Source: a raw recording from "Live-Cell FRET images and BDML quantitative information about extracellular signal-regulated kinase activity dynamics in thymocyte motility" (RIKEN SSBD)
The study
The authors use two-photon imaging of T-lineage cells from Lck-EKAREV-NLS mice, which carry a nuclear FRET biosensor for ERK, in a lymph node, an explanted thymic lobe and thymic slices. In overlay experiments, sorted thymocytes with or without MEK inhibitor (U0126) pretreatment are seeded onto unlabelled C57BL/6 thymic slices.

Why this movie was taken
It is one of several no-inhibitor recordings of CD4/CD8 double-positive thymocytes in the cortex, collected for comparison with U0126-pretreated cells filmed on other dates. Green is CFP + FRET, magenta red-channel autofluorescence, blue probably collagen second harmonic (channel identities inferred). Labelled thymocytes are few, sometimes dim: smooth green discs about 5-7 µm across. Most other signal (white or magenta bodies, green specks and clusters) is inferred to be host autofluorescence. Colour and brightness do not report ERK activity here. Maximum projection of 11 planes 3 µm apart, so cells can enter or leave in depth; drift is not corrected and the brightest bodies are clipped. Field 127 µm wide; 60 frames about 30.7 s apart, 0 to 30.2 min. "Partial" in the file name may mean an excerpt.

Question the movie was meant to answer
Whether and how do untreated double-positive thymocytes move within the cortex of a thymic slice?

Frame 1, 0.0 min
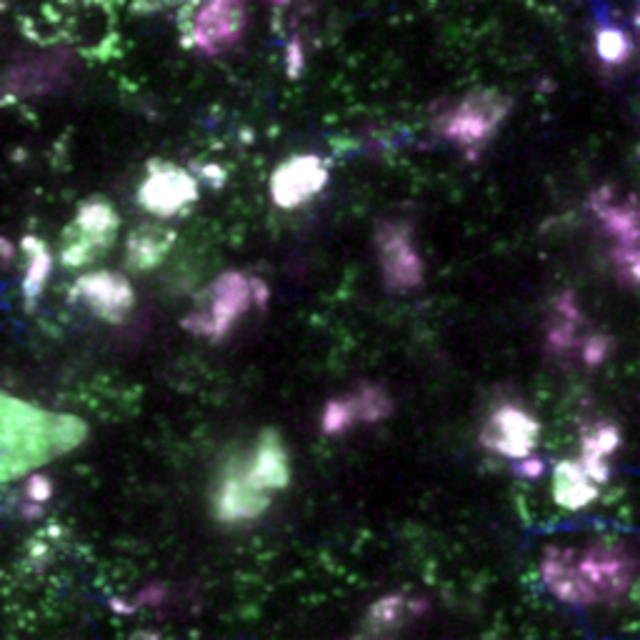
A slice of thymic cortex is normally packed with CD4/CD8 double-positive thymocytes threaded through a mesh of cortical epithelial cells, with dendritic cells and macrophages that present antigen or clear dying thymocytes. In other work, thymocytes not yet positively selected crawl at about 6-8 µm/min (PMC4528182), probably in a largely random search for self-peptide-MHC on the epithelium. T-cell receptor signals activate ERK through MEK, and ERK activity may in turn influence crawling. This recording, without inhibitor, sets the baseline for cells whose MEK was blocked by U0126.

Only the seeded thymocytes carry EKAREV-NLS, so each should appear as a smooth nucleus, giving the cell's position but not its outline or leading edge. The best candidate is a faint, smooth disc, roughly 4-5 µm across, lying beyond the upper collagen strand: it has sensor signal without red autofluorescence, as a labelled nucleus should. Unlabelled host thymocytes probably fill much of the dark space. Host cells dominate the signal. The study identifies the lumpy bodies, roughly 8-14 µm across and bright in several channels, as dendritic cells, though no marker here separates them from debris-loaded macrophages; the fine specks are probably granules in stromal cells. The large tapered body with a rounded tip also carries red autofluorescence throughout, which marks it as host tissue. One frame cannot show whether the thymocyte is migrating.

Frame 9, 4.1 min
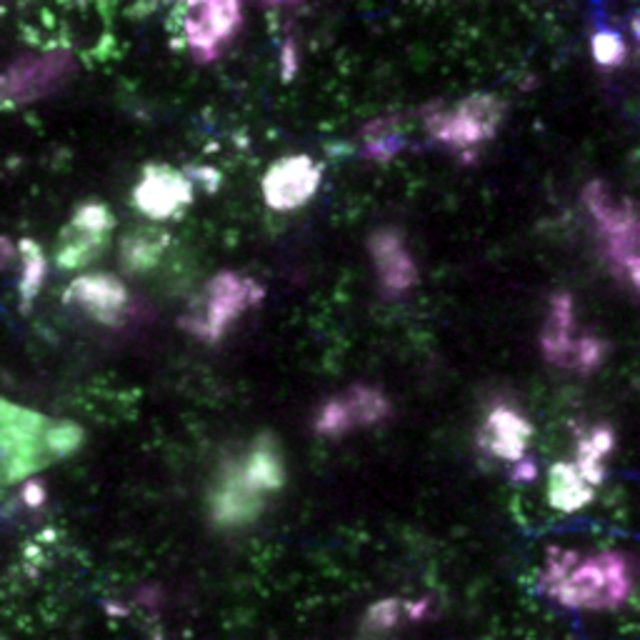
The labelled thymocyte is crawling. For the first two minutes its nucleus wanders about 2 µm and gains little ground; it then advances about 7 µm in the next two minutes toward the upper collagen strand, lengthening along its path just before its fastest half-minute step. The surrounding tissue shifts only about 0.5-1 µm, so slice movement cannot explain this. Alternating slow and fast phases suit a double-positive cell searching the stroma, and the net pace of about 2 µm/min is slow beside the 6-8 µm/min reported for pre-selection thymocytes (PMC4528182), although movement in depth is not counted.

The rounded tip of the large tapered host body moves about 1 µm, only as far as the slice drifts. The probable dendritic cells also keep their places. A few change outline or internal texture, and the red-channel patch beside the collagen strand strengthens. Process movement or shifting debris vacuoles could explain this, but some bodies sharpen while others blur, so a shift in depth is at least as likely.

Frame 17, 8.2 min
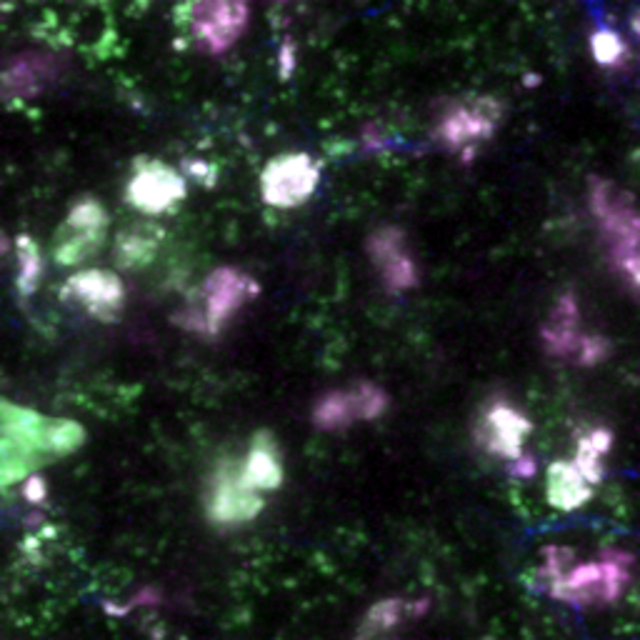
The crawling thymocyte pauses, runs and turns. Its nucleus stays within about 1 µm until 5.6 min, covers about 5 µm in the next minute toward the upper collagen strand, then turns back about 15 µm short of it and retreats some 3 µm by 8.2 min. Because the turn cancels part of the run, net displacement is only about 4 µm from a much longer path, as expected of an undirected search. Contact with unlabelled epithelium or a host cell could prompt the turn, but no contact is resolved.

The tapered host body moves less than 1 µm. The tissue shifts unevenly, about 1 µm in the densest host-cell cluster and less elsewhere, suggesting the slice is relaxing. The red-channel patch beside the strand fades as the cleft in the two-lobed host body sharpens; this opposite change favours refocusing over remodelling of either cell. A small red-positive body beyond the strand, visible from the start as a faint 3-4 µm ring, jitters by a few micrometres and becomes compact and bright. It carries red autofluorescence, unlike the thymocyte, so it is probably host debris.

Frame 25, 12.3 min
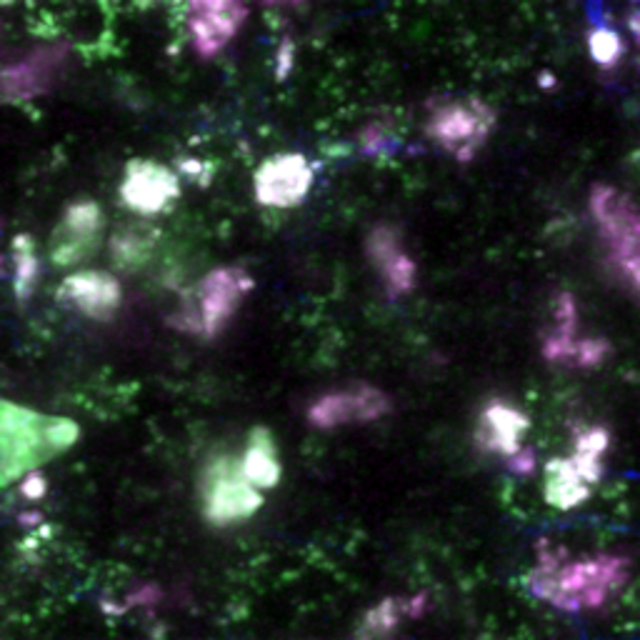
The thymocyte runs back over ground it has already covered. Its nucleus travels about 8 µm away from the strand between 8.2 and 10.2 min, near 4 µm/min, and comes within 3 µm of where it began the recording. It then turns again and drifts sideways by about 4 µm up to 12.3 min. Surrounding tissue moves less than 1 µm. Retracing its steps means this cell is searching a small patch of cortex, rather than moving steadily in one direction. Its nucleus is also brighter from about 10 min, which probably reflects a better position in depth, not ERK activity.

The small red-positive body moves about 3 µm, mostly by 10 min, dims midway and brightens again. Such jumping and flickering without a sensor-only nucleus fits debris jostled or carried by an unseen host cell. The probable dendritic cells hold position; one near the opposite margin resolves into an angular, branched shape, and the red patch beside the strand strengthens again, through remodelling or refocusing.

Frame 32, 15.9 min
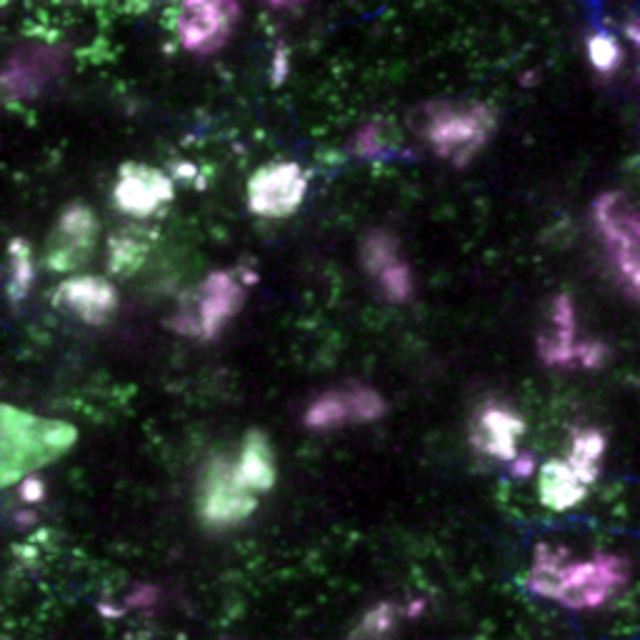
The thymocyte sets out toward the upper collagen strand a second time. Its nucleus travels about 8.5 µm from 12.3 to 15.9 min, while nearby tissue drifts about 1 µm. Most of the advance, about 6 µm, comes between 12.8 and 14.3 min, after which it slows. The net pace is about 2.4 µm/min. It ends close to the place where it turned at 6.7 min, so the same local stroma is being revisited; a path between unlabelled cells or a chance return would both produce this.

The host cell beside the strand, a probable dendritic cell, shows a ring-like pocket about 3-4 µm across from about 13.8 min. It lies 8-10 µm from the thymocyte's nucleus, so nothing suggests that it holds this cell; a vacuole or curled process is possible, but the cleft in the two-lobed body softens over the same minutes, so a depth shift may help reveal it.

The small red-positive body shifts about another 4 µm and disappears intermittently, consistent with debris moving in depth. In the densest host-cell cluster a bright granule separates slightly from its angular neighbour, through process movement or refocusing.

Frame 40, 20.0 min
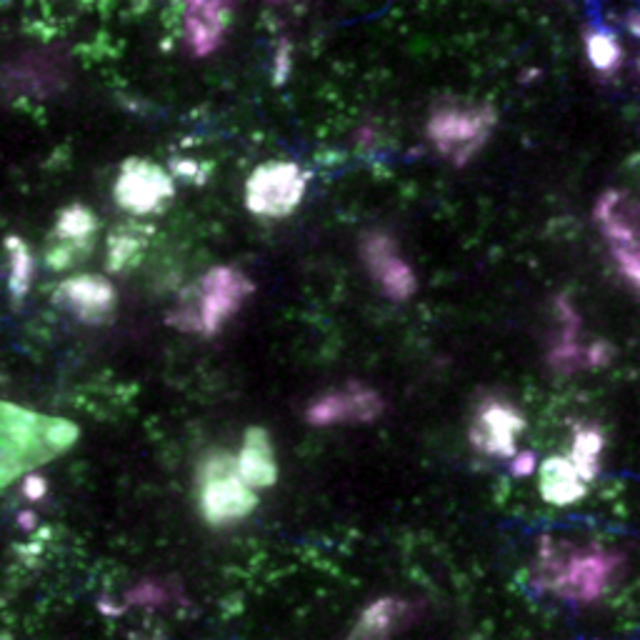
The thymocyte stops, then reverses abruptly. Its nucleus stays within about 2 µm from 15.9 to 17.9 min, at nearly the same place as its earlier turn, then moves about 6 µm away from the strand in a single minute and slows again by 19.4 min. That burst is near the 6-8 µm/min reported for pre-selection thymocytes (PMC4528182), whereas the net pace over the interval is only about 1.6 µm/min because of the stop. Nearby tissue shifts less than 1 µm. The same nucleus can be followed through the turn, so a second cell is not needed to explain it. Brief contact with stroma could cause the stop, but the contact partner is not labelled.

The ring-like pocket in the host cell beside the strand is lost by about 18-19 min. The red patch dims while the two-lobed body brightens and its cleft reopens, so a shift in slice depth probably contributes.

The small red-positive body fades for several minutes and returns near its former place. The granule that separated from the angular host cell is no longer distinct after about 18 min; a retracting process or the same depth shift could account for it.

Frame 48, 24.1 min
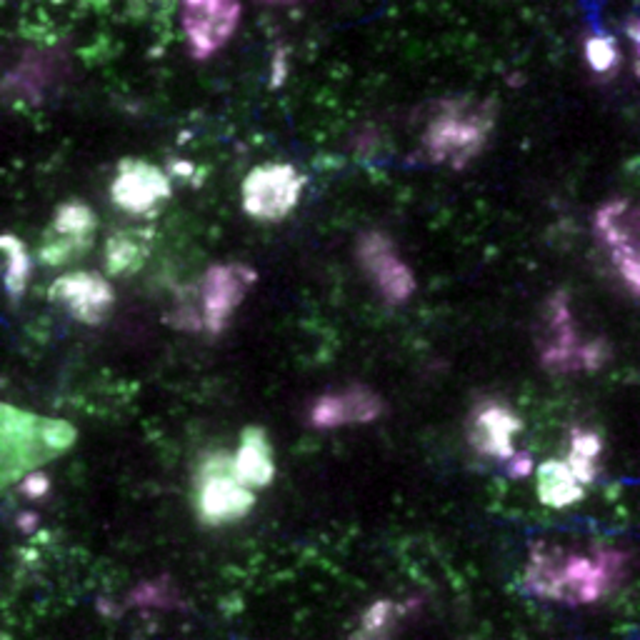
The thymocyte now stops for several minutes. Relative to the tissue around it, its nucleus stays within about 1 µm throughout these four minutes, with no net advance; the roughly 1 µm it shifts is slice drift. The nucleus stays visible and smooth, so the cell has not left the imaged depth. In other work, cortical thymocytes that meet a strong T-cell receptor ligand arrest as calcium rises (PMC3660248), but T cells also pause spontaneously, and this movie reports neither calcium nor ligand. An ordinary pause on stroma is probably the simpler explanation.

The small red-positive body keeps moving while the thymocyte rests: it shifts about 4 µm one way by 21.0 min, reverses, almost disappears, and ends dimly 3-4 µm beyond its starting point on the other side. Debris jostled or carried by an unseen host cell fits this better than slice drift.

In the densest host-cell cluster, the angular probable dendritic cell again shows a granule at its corner from about 21.5 min, which persists while the main body dims. A debris-bearing process may be extending and retracting, but a neighbour simultaneously resolves a bright arc, so refocusing remains a plausible shared cause.

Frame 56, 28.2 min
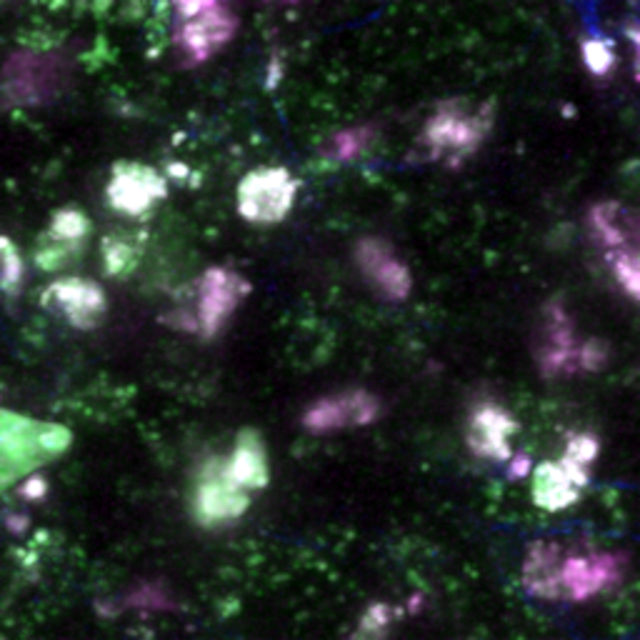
The thymocyte remains in its long pause. Its nucleus creeps only about 2-2.5 µm toward the strand in four minutes, far less than in its earlier runs. The disc is still smooth until about 27 min and then fades to roughly half its earlier contrast, most probably because the cell sinks slightly in depth, though slice movement would have the same effect. A pause of about eight minutes is compatible with contact with stroma, and loss of viability cannot be excluded, but a smooth nucleus without fragmentation does not favour death.

The small red-positive body drops out of its last position early on. At 27.6-28.2 min a similar-sized, whiter body appears about 12 µm away; without a visible path, it could be the same debris carried by an unseen cell or different debris entering the imaged depth.

In the densest host-cell cluster, the angular probable dendritic cell keeps its corner granule throughout, which favours a real structure over flicker. The red patch beside the collagen strand strengthens again from about 26.6 min while the two-lobed body dims, so focal drift remains likely, though a moving host process could contribute.

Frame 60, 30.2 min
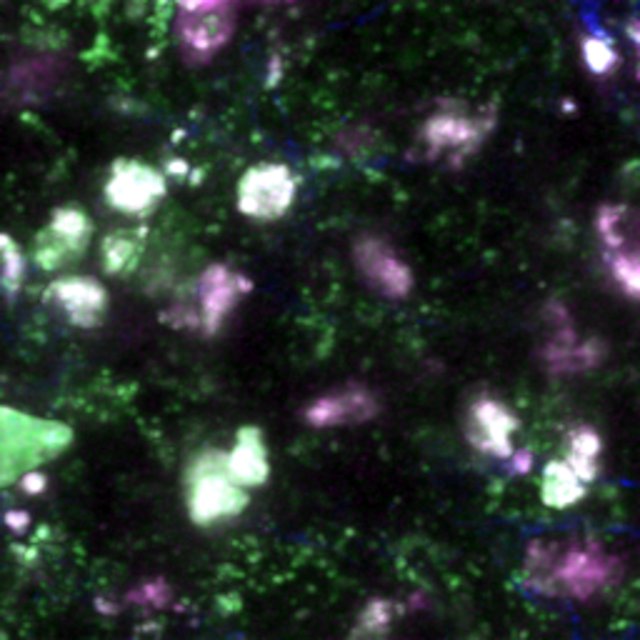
The thymocyte ends the recording still paused. Its nucleus moves no more than about 1 µm in the last two minutes and stays dim but detectable, without a further steady loss, so the cell has neither resumed its search nor clearly left the imaged depth. Its stop has now lasted about ten minutes, against about twenty minutes of intermittent crawling before it.

The host tissue shows that focus is still changing. The red patch beside the collagen strand fades as the two-lobed body brightens and its cleft sharpens, reversing the previous interval's pattern and favouring focal drift over remodelling of the host cells. The angular probable dendritic cell still keeps its corner granule, and the whiter small body persists, shifting only about 1 µm.

Over 30 minutes this cortex offers one labelled thymocyte that twice approached the same place near the strand, twice turned back, and then stopped. That is a clear example of confined, stop-and-go searching, but one cell is too little to set a baseline speed.

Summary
In the thymic cortex, double-positive thymocytes search for self-peptide-MHC on epithelial stroma; in other work, pre-selection cells crawl at about 6-8 µm/min (PMC4528182). EKAREV-NLS marks only nuclei of seeded thymocytes, and brightness here does not report ERK activity.

One labelled thymocyte, a faint, smooth nucleus with sensor signal but no red autofluorescence, can be followed for the whole recording. It advances about 8 µm toward the upper collagen strand by 4.1 min, turns back at about 6.7 min, and by 10.2 min is within 3 µm of its starting place. It makes a second approach from 12.8 to 15.9 min, stops for two minutes near its earlier turning place, reverses by about 6 µm between 17.9 and 18.9 min, and then stays almost still from 20 min to the end, fading after about 27 min.

Stationary host cells dominate the signal; the study identifies them as dendritic cells, and no marker here separates them from macrophages. The slice deforms unevenly: some bodies shift 5-6 µm over 30 minutes, others only 2-4 µm. The large tapered body and its rounded tip carry red autofluorescence, so neither is a thymocyte; the tip moves about 3 µm with the tissue. Host outlines and textures change, but opposing changes among neighbours make depth drift a likely contributor.

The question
Yes, for one cell: an untreated double-positive thymocyte moves through the cortex by stop-and-go, turning movement that stays within a patch about 14 µm across. Half-minute steps average about 3 µm/min in the first 20 min, with bursts of 6-7 µm/min, then about 1 µm/min during the pause, part of which is measurement noise. Tissue drift, roughly 0.1-0.2 µm/min, is too slow to explain the runs. Only one signal of this kind is present in its neighbourhood in most frames, so a single continuous track is the best reading, although the nucleus is dim and movement in depth is not measured. What stopped or turned the cell is not visible. One cell cannot give a motile fraction, a baseline speed or an effect of MEK.

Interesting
1. The thymocyte turns at nearly the same place at 6.7 and about 17 min, within about 2 µm after allowing for tissue drift. An unlabelled stromal contact or a barrier may sit there, or the return may be chance. Confidence in the return is moderate, in its cause low. Label epithelium and dendritic cells, and track many thymocytes through full depth.

2. The probable dendritic cell beside the upper strand shows a ring-like pocket about 3-4 µm across from 13.8 to about 17.4 min, lost by about 18-19 min. It may be a vacuole or a curled process, though focus changes over the same minutes. It is 8-10 µm from the thymocyte's nucleus. Image single planes with a membrane and lysosomal label.

3. A bright, compact host body looks nearly solid at 0 min, is mottled by about 4 min, and from about 15 min shows a distinct bright granule that persists to the end. Debris-filled vacuoles may be rearranging. Confidence is low to moderate, because clipping and focus can hide or reveal texture. Image unclipped single planes with a lysosomal dye.

